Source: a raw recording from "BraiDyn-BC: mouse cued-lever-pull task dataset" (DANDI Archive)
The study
Water-restricted, head-fixed mice were trained over 15 sessions to pull a lever with the right forelimb within 1 s of a tone and hold it for a water drop, during wide-field calcium imaging of the dorsal cortex. The collection (25 mice) links cortex-wide activity to movement and learning.

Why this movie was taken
One excerpt of many, not chosen for its content. Awake female VGluT1-Cre::Ai162 mouse, 109 days old, training day 13. GCaMP6s in excitatory neurons reports population calcium, not single cells, through intact skull. Left: blue-excited fluorescence. Right: blue minus violet dF/F (reduces blood-flow signals; some remain on vessels), relative to each pixel's 25th percentile in the clip, -6.8% black to +29.3% white. Olfactory bulbs top, visual cortex bottom, left hemisphere left; picture may be rotated or mirrored. 199 frames, 0-59.4 s, 9 raw frames averaged (about 0.3 s per frame), so faster events blur. No spatial scale. Tones (0.2 s): 3.8 s (pull too short, no water), 35.2 s (successful; water 35.5 s). Lever pulling also occurs outside trials, including 16.3-19.0, 20.6-23.1, 25.8-27.0, 35.3-41.0, 45.3-46.6, 57.5-58.3 s; many bouts include licking. Body movement (load sensor) is highest from 58 s.

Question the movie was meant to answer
Does cortical activity change around tones, pulls, licks, reward or body movement, and if so where and when?

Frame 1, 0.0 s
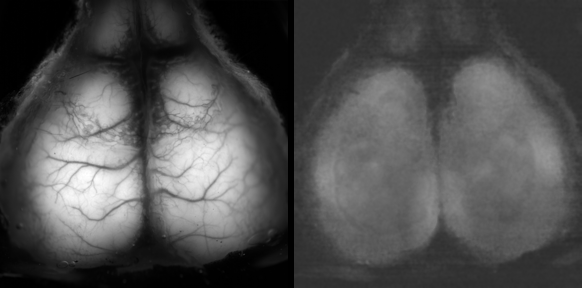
The excitatory neurons of the mouse's dorsal cortex are the subject here. Calcium enters them when they fire, and GCaMP6s brightens as it binds that calcium, so each patch sums the cell bodies, dendrites and axons of many neurons, weighted toward the upper layers. The raw image shows both hemispheres, from frontal motor areas through somatosensory cortex to retrosplenial cortex along the posterior midline and visual cortex behind; surface vessels look dark because haemoglobin absorbs light. In other mouse studies, thalamic input, callosal links and arousal-related neuromodulators coordinate these areas, and movement often engages much of the cortex. The experiment asks whether tone, forelimb pull, licking, water or body movement recruits particular areas, although GCaMP6s decay and 0.3 s averaging will merge closely spaced events.

Now, before the first tone, the cortex is already moderately active: dF/F across both hemispheres lies above each pixel's low reference level. The activity is broad and roughly mirror-symmetric, stronger at the frontal poles, along the lateral margins (especially in one hemisphere) and in strips beside the posterior midline, probably retrosplenial cortex, while central territories are weaker. This suggests ongoing, bilaterally coupled activity, perhaps reflecting wakefulness or earlier movement; one frame cannot show whether it is rising or decaying.

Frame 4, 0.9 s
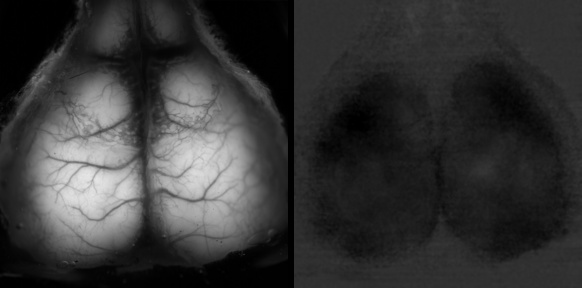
The excitatory population quiets together across both hemispheres, which settles the earlier question: the activity at 0.0 s was decaying. Most of the cortex falls from clearly above its low reference to about that level by 0.6 s and below it by 0.9 s. Tissue outside the cortex changes little, so a lighting change is unlikely. The retrosplenial strips and frontal poles fade early, while the lateral margins and posterior edge hold on slightly longer. Frontolateral cortex, probably motor and anterior somatosensory, ends lowest, especially in the left hemisphere. A small central patch in the right hemisphere, probably somatosensory, fades more slowly.

GCaMP6s releases calcium slowly, so so quick a fall suggests that firing dropped sharply in many areas at once. Shared thalamic, callosal or neuromodulatory drive may have ebbed, perhaps as an earlier movement ended. No tone has sounded, so this is not a cue response. Values below the reference mean a quieter state than usual in this clip, not necessarily silence; imperfect blood-flow correction could contribute.

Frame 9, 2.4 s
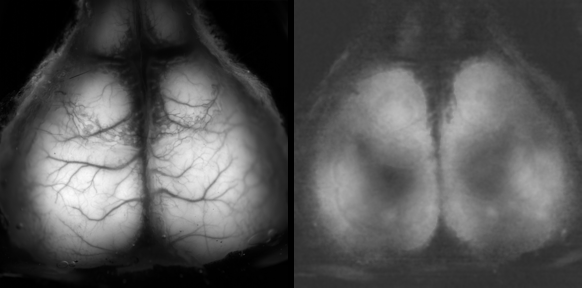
The cortex leaves its quiet state and recruits excitatory neurons in sequence, front and midline first. The lull deepens laterally and posteriorly until 1.2 s. By 1.5 s the frontal poles, probably secondary motor cortex, have risen in both hemispheres, with a weaker rise along the midline into retrosplenial cortex. After a near-pause at 1.8 s, the frontal signal grows and lateral cortex, probably lateral somatosensory with neighbouring temporal areas, joins by 2.1 s. By 2.4 s it is strongly active, as is retrosplenial cortex. The posterior edge, probably visual cortex, lags until the last step. A central island in each hemisphere, probably posterior somatosensory or parietal cortex, stays much weaker.

The tone is still 1.4 s away, so it cannot be the trigger. Callosal and shared thalamic input could explain the symmetry; the frontal lead may reflect self-initiated movement or arousal, or a spontaneous fluctuation. Much slighter changes outside cortex argue against a lighting change.

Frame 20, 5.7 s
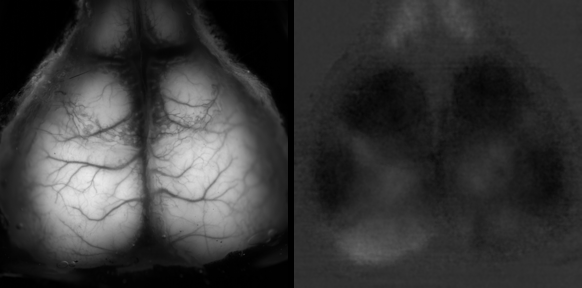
The cortex ends one broad activation and, as the short pull and its licks begin, shifts its excitatory drive to different areas. The pre-tone wave peaks near 3.0 s, with foci in frontal motor and lateral somatosensory cortex (probably whisker region), and is already ebbing at 3.6 s, so the tone at 3.8 s did not end it. The central islands that were weakest at 2.4 s fill in late in this wave and then dip with it.

The pull lasts from 4.0 to 4.3 s and lick contacts from 4.0 to 4.5 s. From 4.2 s the central islands rise again, and by 4.5 s each hemisphere shows an oblique central band, better read as limb and trunk somatosensory cortex than as parietal alone, with posterior, probably visual, cortex also high. A compact focus at the anterior end of the left band, which fits forelimb cortex opposite the pulling limb, reaches about 20% dF/F against about 16% on the right. Forelimb feedback is therefore plausible, although both sides respond. Visual activation without a visual cue may reflect arousal or movement.

Frontal and lateral cortex drop below reference, and by 5.7 s nearly all cortex has quieted, leaving posterior left cortex weakly active. The olfactory bulbs brighten and outlast most of this, perhaps through sniffing or residual blood-flow signal. One trial cannot separate tone, pull and lick.

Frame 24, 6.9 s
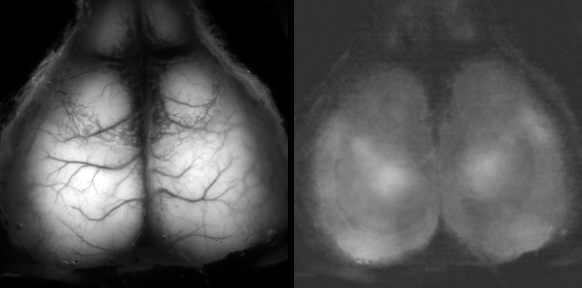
The cortex swings from its quiet state into another broad activation as the animal pulls again from 6.4 to 7.0 s, with a lick contact at 6.5 s. It recruits frontal motor and lateral somatosensory populations before central and posterior ones. By 6.0 s posterior cortex has faded while medial frontal cortex recovers. At 6.3 s both frontal areas and the lateral areas, strongest on the left, are active, but right posterior cortex is still below reference. By 6.6 s excitation spans both hemispheres. At 6.9 s the oblique central bands, probably limb and trunk somatosensory cortex, dominate with the posterior edge, while frontal cortex has stopped rising.

This repeats the 1.5-4.5 s order in about one second, without a new tone but with a new pull. The central bands again rise just after pull onset, as after the pull at 4.0 s, which fits limb feedback or accompanying body movement. Frontal recovery starts just before the pull, so feedback from that pull did not begin the wave; callosal and thalamocortical coupling could carry it onward. Bright vessel outlines at 6.6 s probably reflect residual blood signal, because the raw image does not shift measurably; they do not explain the regional order.

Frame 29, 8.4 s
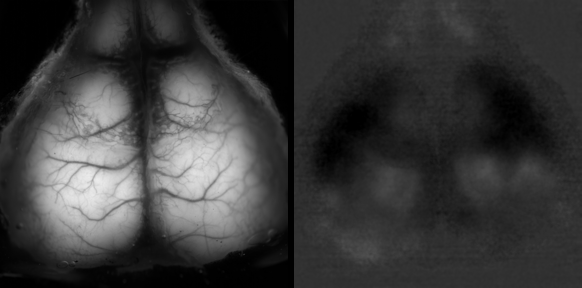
The excitatory network completes its second front-to-back handover and falls quiet once the pull has ended at 7.0 s. Frontal motor populations fade first, while the central bands peak at about 7.2 s and remain strong at 7.5 s. Posterior, probably visual, cortex stays high through 7.8 s, then drops quickly. By 8.4 s frontolateral motor and somatosensory territories are well below reference in both hemispheres, with only weak central and left posterior activity remaining. Body movement is raised over 6-8 s and low over 8-10 s, so the late central and visual activity may follow the movement and lapse with it.

The last active part of each band is a compact patch at its posterior-medial end, which fits trunk somatosensory or parietal cortex better than forelimb cortex. Firing has probably declined in staggered order, through withdrawn shared drive or local inhibition; GCaMP6s decay alone would not readily explain the regional differences. The olfactory bulbs again brighten late, near 7.5-7.8 s, then fade, so sniffing or residual blood signal remains possible. At 8.4 s a weak patch appears in right lateral cortex, perhaps new local activity.

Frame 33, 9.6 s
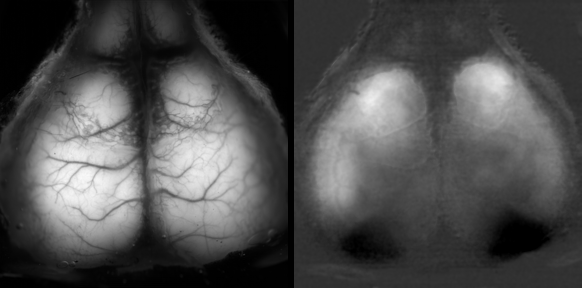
The cortex launches a third front-first activation, with visual cortex left behind, just before a brief pull at 9.9 s and a lick contact at 9.8 s. The central bands fade by 8.7 s, while the right lateral patch seen at 8.4 s briefly strengthens, then almost disappears by 9.0 s. It was a real but local, one-sided transient, probably in posterior-lateral somatosensory or nearby temporal cortex, and the larger wave did not grow from it. Frontal motor populations instead rise weakly on both sides at 9.0 s and strongly by 9.3 s. Lateral cortex follows, with left lateral somatosensory cortex, probably the whisker region, prominent by 9.6 s.

Posterior, probably visual, cortex meanwhile falls well below reference, further on the right, so a uniform lighting or brain-wide blood change cannot explain the pattern. Its drive has probably ebbed, perhaps with active inhibition. The frontal onset leads the pull by 0.6-0.9 s, so pull feedback cannot have started it; preparation of the pull or lick, or an arousal rise that makes both more likely, fits better. Only the onset near 1.5 s had no pull soon after it.

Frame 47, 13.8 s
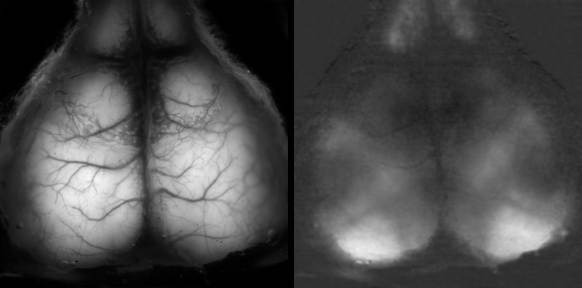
The cortex finishes its third activation, at the brief pull and lick near 9.9 s, and runs a fourth in the same front-to-back order around another pull at 12.7-12.9 s with licks at 12.8-13.0 s. By 10.2 s excitation has spread over both hemispheres, including the central patches (probably trunk somatosensory or parietal cortex) and the previously suppressed visual cortex. Most areas are quiet by 11.1 s, but the frontal poles never fully switch off. They strengthen again from 11.7 s, about 1 s before the pull, while central and especially visual cortex sink below reference, and lateral somatosensory cortex joins by 12.3 s. Central bands and visual cortex dominate at 13.2 s, after the pull; by 13.8 s frontal cortex is quiet and visual cortex remains strongly active.

Frontal and visual populations thus repeatedly alternate, which argues for staggered drive rather than one uniform arousal signal. Frontal activity before the pull fits preparation, and central and visual activity after it fits feedback or movement-linked arousal, with thalamocortical and callosal loops carrying it. The olfactory bulbs follow the late phase too, dim at 11.7-12.3 s and bright by 13.8 s, so sniffing or residual blood signal may be coupled to the cycle.

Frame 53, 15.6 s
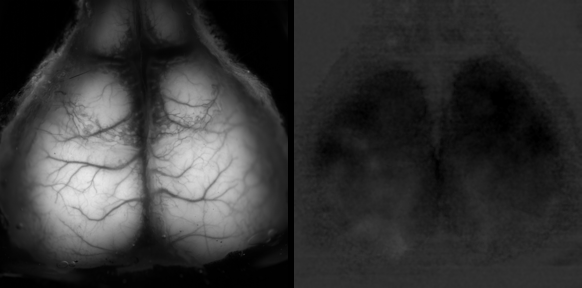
The posterior cortex rebounds once before nearly the whole dorsal cortex falls quiet, this time without a frontal lead. Visual cortex dims through 14.4 s, while retrosplenial cortex beside the midline, low at 14.1 s, begins to recover. By 14.7 s visual cortex, the central bands and lateral somatosensory cortex are active again on both sides, but frontal motor cortex barely rises. The front-to-back order is therefore common rather than obligatory: posterior areas can be re-excited on their own, perhaps by thalamic or arousal-related input.

The olfactory bulbs also dip at 14.1 s and brighten at 14.7 s, strengthening their link to posterior activity; sniffing, slight motion or residual blood signal could contribute.

From 15.0 s frontal cortex drops first, then lateral cortex. By 15.6 s both are far below reference, leaving only a weak left posterior patch, probably visual cortex. No tone or listed pull occurs here; the next listed pull bout begins 0.7 s later, so no frontal build-up toward it is visible yet.

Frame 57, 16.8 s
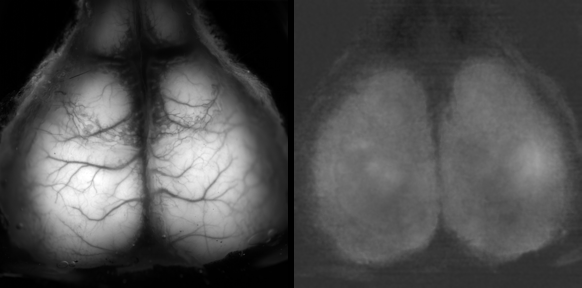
The cortex starts a broad activation as the pull bout begins at 16.3 s, but frontal and retrosplenial populations begin recovering beforehand. At 15.9 s the anterior frontal margins lift on both sides while posterior cortex sinks. By 16.2 s retrosplenial cortex also recovers, and a right lateral patch, probably whisker or neighbouring somatosensory cortex, emerges within suppressed tissue. The main surge comes by 16.5 s, with visual cortex again lagging, especially on the right, and filling in by 16.8 s as small central left patches strengthen.

The early frontal lift could reflect pull preparation: three of the four earlier front-first waves also came with a pull within about a second, and only the one at 1.5 s did not. It is much weaker than before the pulls at 9.9 and 12.7 s, so frontal lead varies from pull to pull. The strongest focus lies in the hemisphere on the same side as the pulling forelimb, arguing against contralateral forelimb feedback as the main source; whisking, face movement or arousal are plausible contributors. The olfactory bulbs stay dim, as in earlier early phases, so the rise is not uniform.

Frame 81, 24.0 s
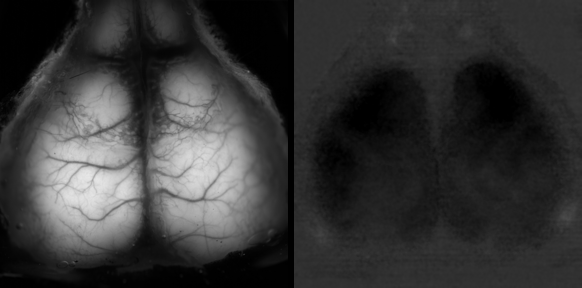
The cortex passes through opposing activity states across two pull bouts, so a bout of pulling has no single cortical map here. Within the first bout the opening activation ebbs and most cortex is near or below reference at 17.7 s. At 18.0 s frontal motor and anterolateral populations are strongly active while visual cortex lies far below reference on both sides. By 19.2 s, just after that bout, visual cortex is among the most active areas, and it peaks at 19.8 s. Much of this pattern persists, weaker, at 20.4 s between bouts.

The second bout, unlike the first, includes lick contacts (20.6-21.6 s). By 21.6 s excitation occupies visual cortex and the central bands, which stayed weak through the first bout, with compact foci at their anterior ends that fit limb somatosensory cortex; frontal and posterior-lateral areas are weaker. The foci are bilateral but reach about 25% on the left, opposite the pulling limb, against 20% on the right, so limb feedback may contribute, as may licking or other body movement, which is also higher here. The olfactory bulbs are bright too; bright midline vessels leave residual blood signal possible.

Activity has largely faded by 22.8 s, before the bout ends, and by 24.0 s nearly all cortex is quiet, frontal areas most deeply. Bout length is therefore a poor guide to activity, probably because a bout contains uneven movement.

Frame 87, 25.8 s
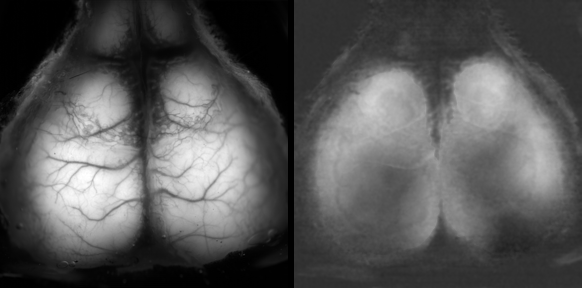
The cortex climbs from its deepest, most uniform lull into another front-first activation, and this one begins well before the pull bout at 25.8 s. At 24.3 s nearly all of both hemispheres lies far below reference. Medial frontal populations, probably secondary motor cortex, recover by 24.6 s and are clearly active by 24.9 s, about 0.9 s before the bout, while visual cortex sinks further, especially on the right. Retrosplenial cortex recovers by 25.2 s and rises with frontal cortex by 25.5 s. The surge comes at 25.8 s, as the pull and lick contacts begin, with lateral cortex, probably including whisker somatosensory cortex, joining on both sides as right visual cortex still lags.

Forelimb feedback therefore cannot have started the wave. The early frontal drive could be preparation: it leads the pull by about as much as it led those at 9.9 and 12.7 s. Only the wave at 1.5 s had this frontal start without a pull soon after, so a shared arousal or movement-initiation signal might make pulling more likely rather than command it. The abrupt final step may add movement-related input, although faint vessel outlines suggest some residual blood signal.

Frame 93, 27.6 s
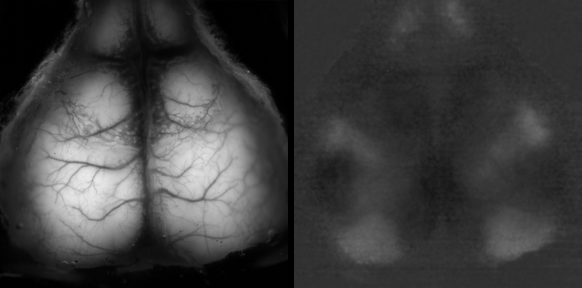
The cortex completes its front-to-back handover during the pull and narrows to somatosensory and visual populations. At 26.1 s excitation fills both hemispheres, including the lagging right visual cortex; the bright midline vessels are probably residual blood signal. Frontal motor cortex fades first, by 26.4 s, exposing a compact focus that fits forelimb cortex, sharper in the left hemisphere (about 20% against 16%), opposite the pulling limb. Similar foci appeared at 4.5 s and in the 20.6-23.1 s bout, again stronger on the left, so limb feedback gains support, though the right side is also active.

By 27.0 s, as the bout ends, oblique bands and visual cortex dominate. By 27.3 s the bands' anterolateral ends stand out, stronger on the right and possibly face or mouth cortex. Lick contacts ended at 26.4 s, so licking alone would explain them only through slow decay or mouth movements that miss the spout. Neighbouring posterior-lateral tissue, probably whisker cortex, falls to reference and then slightly below it, so somatosensory subregions separate. The olfactory bulbs brighten late again.

By 27.6 s remnants are fading. Their brief persistence after the bout may partly reflect slow GCaMP6s decay.

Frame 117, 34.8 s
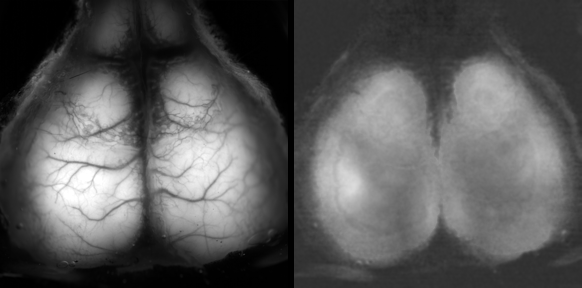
The cortex activates briefly with each of three short pulls, falls quiet between them, and then builds a frontal-led wave before the second tone. The pulls come at 28.5, 30.1 and 31.7 s, with lick contacts at the first two. Cortex-wide activity peaks at 28.8 s, weakly at 30.3 s, and again at 32.1 s, with troughs at 28.2, 29.7 and 31.2 s. At 28.8 s excitation spans both hemispheres, with compact central foci, sharper on the right, that fit limb somatosensory cortex. The same foci return at 30.3 s, which strengthens their link to limb movement, although both sides respond. No frontal lead is resolved before these short pulls: activity rises in the same 0.3 s frame as the pull or the next. Midline vessels brighten at the first two pulls, so a movement-linked blood signal probably adds to them.

At 32.4 s visual cortex and the oblique bands dominate, with bright olfactory bulbs as in earlier late phases. Frontal poles rise from 33.0 s while visual cortex is still active, and by 33.6 s frontolateral populations, probably motor and neighbouring orofacial cortex, are strongly active on both sides. By 34.8 s excitation is cortex-wide, peaking in left lateral, probably whisker, cortex, which was suppressed at 33.6 s.

No pull or lick accompanies this last wave, and the tone comes 0.4 s after 34.8 s, so neither can have started it. Anticipation or unlisted movement is possible, but any tone response will ride on this activity.

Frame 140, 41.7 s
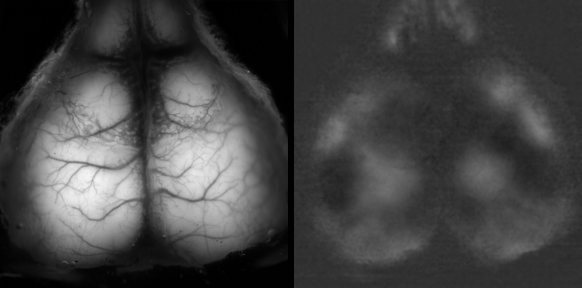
The cortex holds a somatosensory-visual pattern through the successful trial and the long pull bout, with activity highest in the central bands. The pre-tone wave is already shrinking in the frame that spans the tone, and no new cortex-wide rise follows it directly. The bands rise from 35.7 s, after the pull and licks begin at 35.3 s, and by 36.0 s activity has narrowed to the bands, anterolateral strips and visual cortex. At 37.2 s the bands' anterior ends, probably limb cortex, are strong, especially on the left, opposite the pulling limb; by 38.4 s the peak lies posterior-medially, nearer trunk or parietal cortex. Frontal motor cortex stays weaker, partly recovering by 40.5 s. The olfactory bulbs brighten steadily to 38.1 s.

The pattern lasts more than 5 s, with only a partial dip near 39.9 s, while body movement stays well above average (1.4-1.9 over 36-42 s). Limb and trunk feedback or movement-linked arousal therefore explain it better than reward alone. The strips fit tongue-jaw somatosensory cortex, which lies anterior to whisker cortex at the lateral edge in other mice (PMC6859494). They strengthen after the last recorded lick contact at 37.1 s and dominate at 41.7 s, after the bout's end at 41.0 s, so spout licking cannot explain them; chewing, grooming-like or other face movement might. Neighbouring, probably whisker, cortex is then slightly below reference. Tone and water responses cannot be separated from movement.

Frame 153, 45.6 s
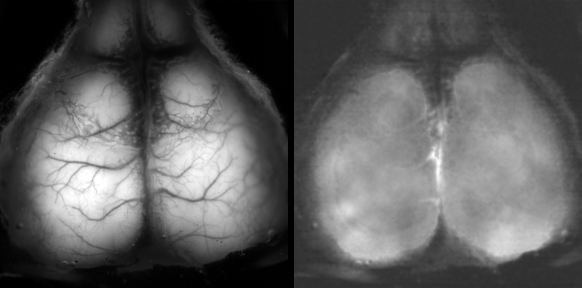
The cortex leaves the prolonged somatosensory-visual state as body movement falls, and later resumes a frontal-lateral-to-central wave before a pull. By 42.3 s the anterolateral strips have nearly merged into weak, broad activity; no licks are recorded here, so their fading fits GCaMP6s decay or an end to other face movement. A pull at 42.3-42.8 s, without lick contacts and with little body movement, brings only this weak rise and no clear limb foci, so a lever pull alone does not guarantee a strong wave. At 42.9 s posterior, probably visual, areas are locally active on both sides. By 43.8 s the central bands are suppressed and frontal motor and lateral populations are weakly active; left visual cortex is clearly below reference while the right stays active, so the hemispheres can separate briefly.

Excitation covers both hemispheres by 44.4 s, about 0.9 s before the bout at 45.3 s, so feedback from that pull cannot have started it. At 45.0 s medial frontal, left whisker and visual populations peak together, so visual cortex does not lag this time. By 45.6 s, during the pull and its licks, the central bands have filled in as the left whisker focus weakens. Bright midline vessels probably reflect residual blood signal. Preparation or rising arousal could explain the lead.

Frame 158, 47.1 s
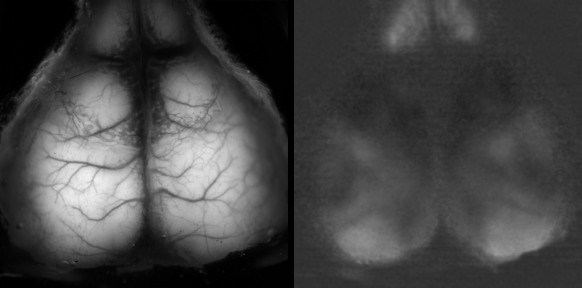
The cortex hands activity from limb somatosensory to visual populations during this short pull, then quiets from the front. At 45.9 s, about 0.6 s into the bout, compact foci that fit limb cortex appear in both hemispheres. Their timing suits limb feedback, but they are about equally strong on both sides, so bilateral limb movement or the recurring cycle fits as well as feedback from the pulling forelimb alone. The midline vessel signal fades quickly, as expected if motion or blood flow at pull onset caused it.

By 46.5 s visual cortex has brightened while frontal, limb and neighbouring, probably whisker, populations dim. Visual firing has therefore probably risen anew; slow GCaMP6s decay alone cannot explain it. A weak medial frontal patch lingers to 46.8 s. By 47.1 s, after the bout, frontal cortex is below reference and visual cortex is fading, but the olfactory bulbs stay bright, again outlasting most of cortex, perhaps through sniffing or residual blood signal.

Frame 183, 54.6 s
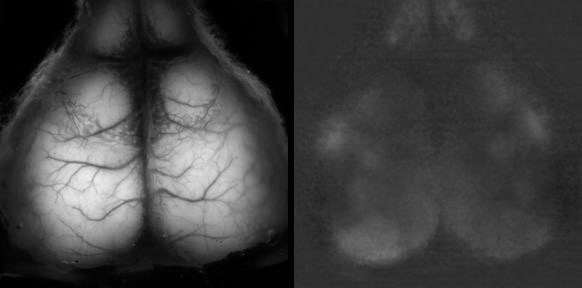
The cortex runs through three activations, each at a pull, separated by deep lulls. The pulls come at 49.3-49.5 s (with licks), 51.0 s and 53.4-54.4 s (with licks). At 48.3 s medial frontal and retrosplenial populations are weakly active while the central bands are suppressed; left visual cortex lies below reference and the right stays weakly active, as at 43.8 s. By 49.5 s excitation spans both hemispheres, and it has gone by 50.7 s. A weaker broad rise follows the pull at 51.0 s and peaks at 51.3 s, and at 52.2 s nearly all cortex is deeply quiet, frontolateral areas most. Frontal motor cortex rises from 52.8 s, about 0.6 s before the third pull, with lateral (probably whisker) cortex strong by 53.1 s. The central bands fill in at 53.7 s, after the pull and licks begin. Frontal and lateral lead thus fits preparation or arousal, and the late central rise fits limb feedback.

Midline vessels brighten at 49.5 s and 53.7 s, again with pulls, but hardly at 51.3 s; a movement-linked blood signal is likely.

By 54.6 s activity narrows to anterolateral foci, probably mouth and face cortex, and visual cortex, now stronger on the left. Lick contacts ended at 53.7 s, so other mouth movement or the cycle's late phase may sustain the foci. The olfactory bulbs brighten again.

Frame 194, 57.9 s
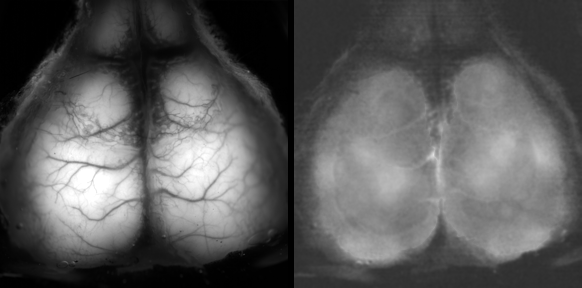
The cortex quiets, makes a false start, then launches a wave that becomes cortex-wide as the pull begins at 57.5 s. The anterolateral foci and visual cortex brighten once more at 54.9 s and outlast the rest at 55.2 s. By 55.8 s the lull is deepest in retrosplenial cortex, unlike earlier lulls that were deepest frontolaterally.

At 56.1 s frontal motor islands, lateral (probably whisker) cortex, strongest on the right, and a retrosplenial patch activate without a pull. At 56.4 s the frontal islands and the right lateral focus hold on, with right visual cortex, and most of this collapses by 56.7 s, so frontal recruitment does not guarantee a full wave. At 57.0 s the midline recovers slightly while lateral cortex stays suppressed. At 57.3 s, in the frame that reaches the start of the pull, medial frontal and retrosplenial populations are active with a left lateral patch, while the central bands remain suppressed. Preparation or rising arousal could explain the slight midline recovery; any stronger lead is too short to resolve here.

By 57.9 s excitation fills both hemispheres and the central bands are among the strongest areas, as limb and trunk feedback would predict, though both sides respond and licks occur too (57.6-58.0 s). Bright midline vessels suggest residual blood signal, which may inflate the surge.

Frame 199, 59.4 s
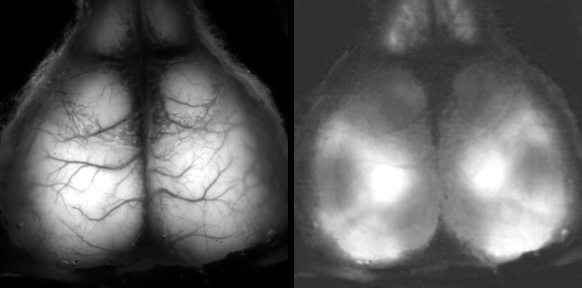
The cortex turns its broad wave into a strong, sustained somatosensory-visual state as body movement reaches its highest level, from 58 s. The central bands sharpen by 58.2 s, and their posterior-medial ends, probably trunk or hindlimb cortex, keep strengthening after the pull ends at 58.3 s. Both foci reach the top of the display range, the left from 58.5 s and more extensively than the right, so their true height is hidden. This bilateral, late rise fits feedback from trunk and limb movement better than from the forelimb pull. Across the clip these bands and visual cortex rise and fall with the 2 s body-movement averages (rank correlation about 0.8), while frontal motor cortex hardly does (about 0.1).

Frontal motor populations weaken by 58.5 s and stay low, while tissue beside the bands, probably whisker cortex, dims relative to them, first and most clearly on the right, though it stays well above reference. Vigorous movement therefore need not come with high frontal activity. The anterolateral strips, probably face and mouth cortex, and visual cortex strengthen through 59.4 s although lick contacts ended at 58.0 s, perhaps through other orofacial movement and arousal. Midline vessel signal fades as the foci grow, so blood flow is unlikely to explain them. The olfactory bulbs again brighten late, possibly through sniffing.

